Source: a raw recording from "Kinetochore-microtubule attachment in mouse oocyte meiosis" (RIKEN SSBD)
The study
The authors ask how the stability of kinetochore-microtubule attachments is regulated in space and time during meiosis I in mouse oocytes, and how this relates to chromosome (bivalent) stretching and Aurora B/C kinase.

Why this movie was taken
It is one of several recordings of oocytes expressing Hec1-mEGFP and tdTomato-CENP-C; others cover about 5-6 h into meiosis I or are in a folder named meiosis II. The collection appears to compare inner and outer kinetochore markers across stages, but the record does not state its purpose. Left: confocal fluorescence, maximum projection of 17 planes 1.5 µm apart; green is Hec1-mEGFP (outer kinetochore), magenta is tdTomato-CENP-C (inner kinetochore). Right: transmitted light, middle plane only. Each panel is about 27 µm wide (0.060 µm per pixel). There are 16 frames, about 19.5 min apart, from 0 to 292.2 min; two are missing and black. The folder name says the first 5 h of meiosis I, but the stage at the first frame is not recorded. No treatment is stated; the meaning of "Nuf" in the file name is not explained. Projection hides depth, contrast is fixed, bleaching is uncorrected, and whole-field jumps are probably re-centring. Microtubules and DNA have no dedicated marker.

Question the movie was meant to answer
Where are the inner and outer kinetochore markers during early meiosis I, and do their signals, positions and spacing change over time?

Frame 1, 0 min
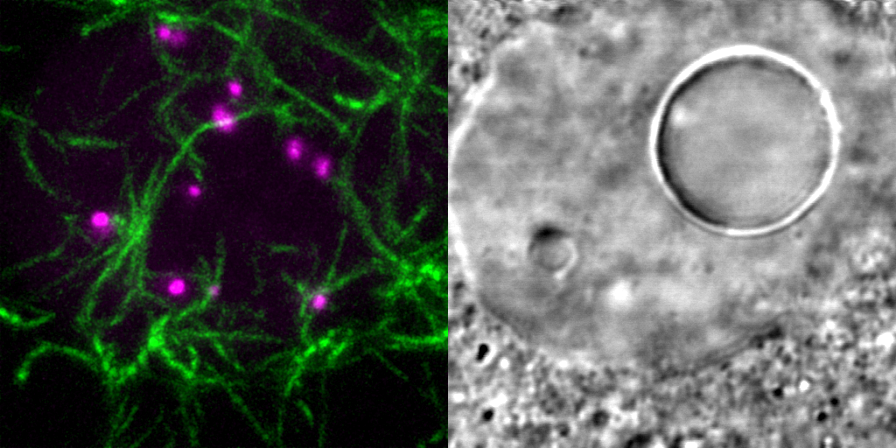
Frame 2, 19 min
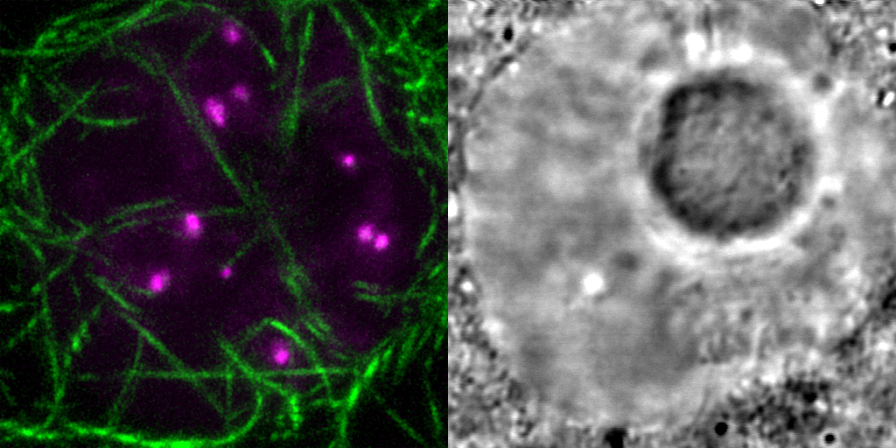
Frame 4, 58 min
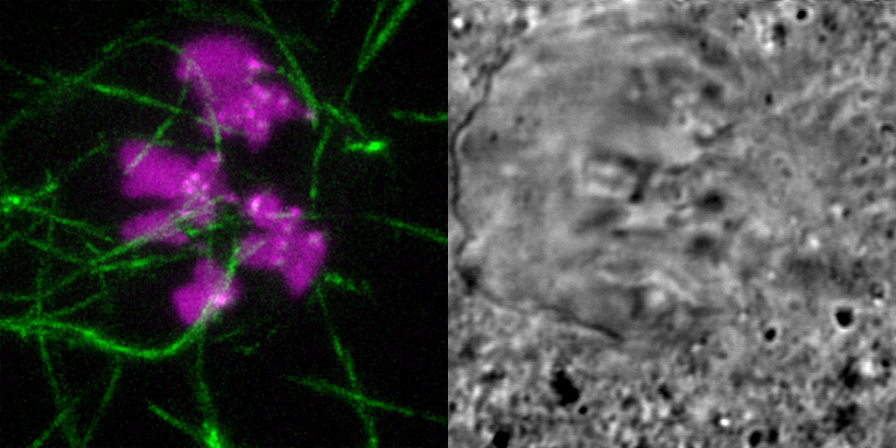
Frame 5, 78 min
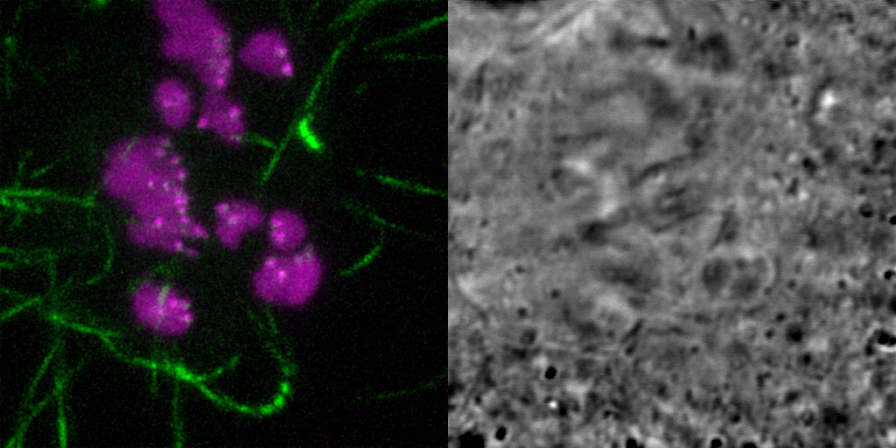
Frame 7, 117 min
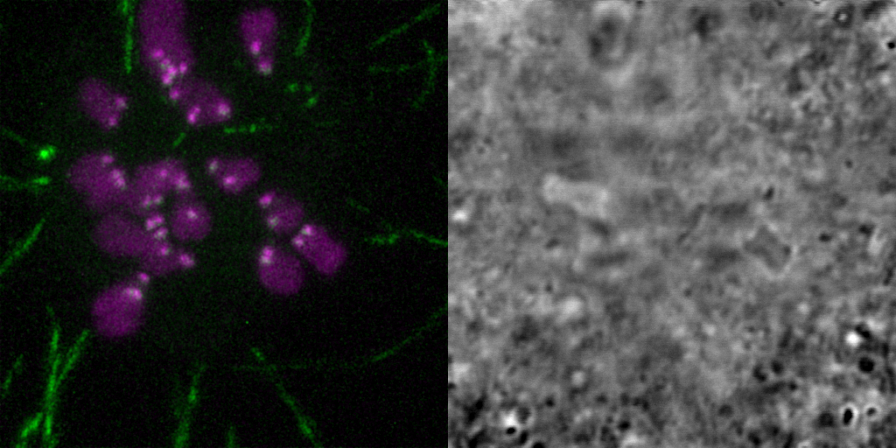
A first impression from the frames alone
Hec1 coats prophase filaments strongly but only faintly marks the later spindle region, suggesting a cell-cycle switch in its affinity for microtubules. Frames: Hec1 lies on a dense network of long filaments at 0-19 min. Filament length falls steeply through 117 min and is almost nil at 292 min. From 214 min fine spindle-like streaks appear in transmitted light, but that region shows only a diffuse Hec1 haze without bright fibres, while kinetochore Hec1 rises and then holds. Knowledge: phosphorylation of the Hec1 tail, for example by Aurora kinases, lowers its microtubule affinity, and CDK1 makes interphase microtubules more dynamic. Inference: filament loss may reflect Hec1 release by meiotic phosphorylation and not only depolymerisation, so the reporter could be reading out Aurora B/C activity. Overexpression may be needed to see the coat, and microtubules are not labelled.

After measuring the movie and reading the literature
Hec1 filaments fade in some oocytes only
In mouse oocytes making a tagged kinetochore protein, bright filaments of it fill the cytoplasm early and nearly vanish by the end in two of four oocytes, but in the other two, bright filaments last for hours into meiosis, which does not fit a simple cell-cycle switch.

The tests that would decide the cause cannot be run here: there is no tubulin channel, no Hec1 mutant and no kinase inhibitor. One test that could be run, for exclusion of filaments from the chromosome zone, came out positive in only one of four oocytes.

What is seen supports the description. At 0-19 min, with the germinal vesicle still visible, Hec1-mEGFP lies on a dense network of long filaments. Filament length in the field falls from about 420 µm to 64 µm at 117 min and 12 µm at 292 min. The later chromosome zone shows green kinetochores on a bounded haze about four times the far cytoplasm. Bleaching is not the cause, since kinetochore green rises and holds. Synthetic filaments at half the real brightness are recovered in the haze, though coats below about 10 units would be missed.

The proposed cause, meiotic release of Hec1 by phosphorylation, is not supported. In the main movie filaments lose length, not coat brightness (29-45 throughout). Of four oocytes, two lose nearly all filaments (main, L26), but L16 keeps 88 µm at 272 min and L23 71 µm at 273 min, and in both the survivors become about twice as bright. Against this reading, L26 does dim slightly at first, 43 to 34, and an all-or-none release from each filament could not be detected.

A spatial version fares no better in general. L16 has a nearly filament-free chromosome zone in 10 of 10 frames from 78 min. The others do not: main 0 of 12, L23 0 of 8, L26 1 of 10, and the last L23 frame has more filament inside than outside. The 5 h movie L13 has Hec1 streaks within the spindle. Projection overlays filaments from other depths, so it can hide exclusion, but it would hardly create L16's empty zone. Steric exclusion by the spindle explains L16 as well as a kinase would.

The haze is present by the first frames after nuclear breakdown and coincides with the granule-free zone. Red also rises there two- to threefold, green about fivefold, so part may be soluble protein and part weakly bound.

The plainest reading, inferred, is that exogenous Hec1, perhaps with Nuf2, bundles cytoplasmic microtubules, or forms polymers, whose fate after nuclear breakdown differs between oocytes. That tail phosphorylation weakens Hec1 binding is established, and the same laboratory has Ndc80 phospho-mutants for oocytes. The source paper and its Figure S2 could not be read. What remains new is a description of probable overexpression filaments in four oocytes.

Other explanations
1. Global meiotic phosphorylation lowers Hec1 affinity everywhere (about 8%). For: tail phosphorylation lowers microtubule affinity; L26 dims slightly at first. Against: filaments do not dim progressively in main, and brighten in L16 and L23; bright filaments persist for hours after nuclear breakdown in 2 of 4 oocytes. An all-or-none release per filament would escape this test.

2. A local kinase zone (e.g. Aurora B/C) keeps Hec1 off microtubules near chromosomes (about 7%). For: L16 only, inside density 0-2.3 against 9.5-17.6 per 1000 px beyond 3 µm at 78-272 min, below a shifted-position null in 10 of 10 frames (p 0.010-0.043). Against: main 0 of 12, L23 0 of 8, L26 1 of 10 frames (p 0.050). L23 at 292 min is enriched inside (3.9 against 1.1, p_high 0.010), with brighter objects inside than outside (70 against 35). L13 has coated streaks within the spindle. Steric exclusion predicts the same L16 pattern. Frames of one oocyte are not independent.

3. Hec1 polymers or aggregates, not microtubules (about 20%). For: thick rods in L23 and MII. Against: curved perinuclear networks and axial streaks in L13 look microtubule-like.

4. The haze is mainly soluble Hec1 in an organelle-poor zone (compatible with the best explanation). For: present in the first readable frames after the nucleus loses its edge; coincides with the granule-free zone; little texture in main and L26 (coherence 0.02-0.07); red also rises about 2-3 fold across the boundary. Against: green rises about 5 fold, and L13 has more texture (0.06-0.19), so weak fibre binding remains possible.

5. Bleaching, focus or field loss. Bleaching is excluded as the main cause by stable kinetochore green; re-centring and the small field remain a source of error in length.

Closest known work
Nearest: PMC7054225 (passages read), a review. Phosphorylation of the Hec1 tail lowers Ndc80 complex affinity for microtubules. Same: the mechanism invoked. Differs: kinetochores and in vitro, not free exogenous Hec1 in oocytes. Left as new: only the description of a Hec1-positive filament network in mouse oocytes with a variable fate (lost in 2 of 4, persisting in 2 of 4).

PMC12214816 (passages read): same group; NDC80-WT/9A/9D and NUF2-HA expressed in mouse oocytes, the reagents that would test this. No cytoplasmic filaments in the passages read.

PMC12056248 (passages read): HEC1-GFP WT/S69A/S69D in mouse oocytes; AURKA phosphorylates Ser69. No filament statement in the passages read.

PMC7253481 (passages read): Ndc80 and Nuf2 in mouse spindle bipolarisation. No filaments in the passages read.

PMC3659288 (passages read): Hec1 depletion and rescue in mouse oocytes. No filament coat in the passages read.

PMC3030568 (passages read): Hec1-EGFP in human cells goes to kinetochores.

PMC6089600 and PMC4686653 (passages read): Aurora B control of NDC80 binding, and 9A-Hec1, at kinetochores.

PMC4501430 (opened, only an introductory passage returned): not informative here.

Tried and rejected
- Bleaching as the cause of filament loss: rejected.
- Poor detection over the haze: rejected for coats of about 16 or more; not for weaker coats.
- Progressive dimming of filaments: not found in main, L16 or L23; a slight early drop in L26.
- Haze growing as filaments disappear: not found. Not decisive, because released protein would be diluted and a projection does not preserve totals.
- General exclusion of filaments from the chromosome zone, kept in my first draft: tested with kinetochores masked and a shifted-position null, and consistent in only 1 of 4 oocytes. Claim narrowed.
- Fibre texture in the haze: weak in main and L26; automatic masks failed in L16 and on main frame 9, so those values were not used.
- Red haze as a control: also enriched, but less than green.

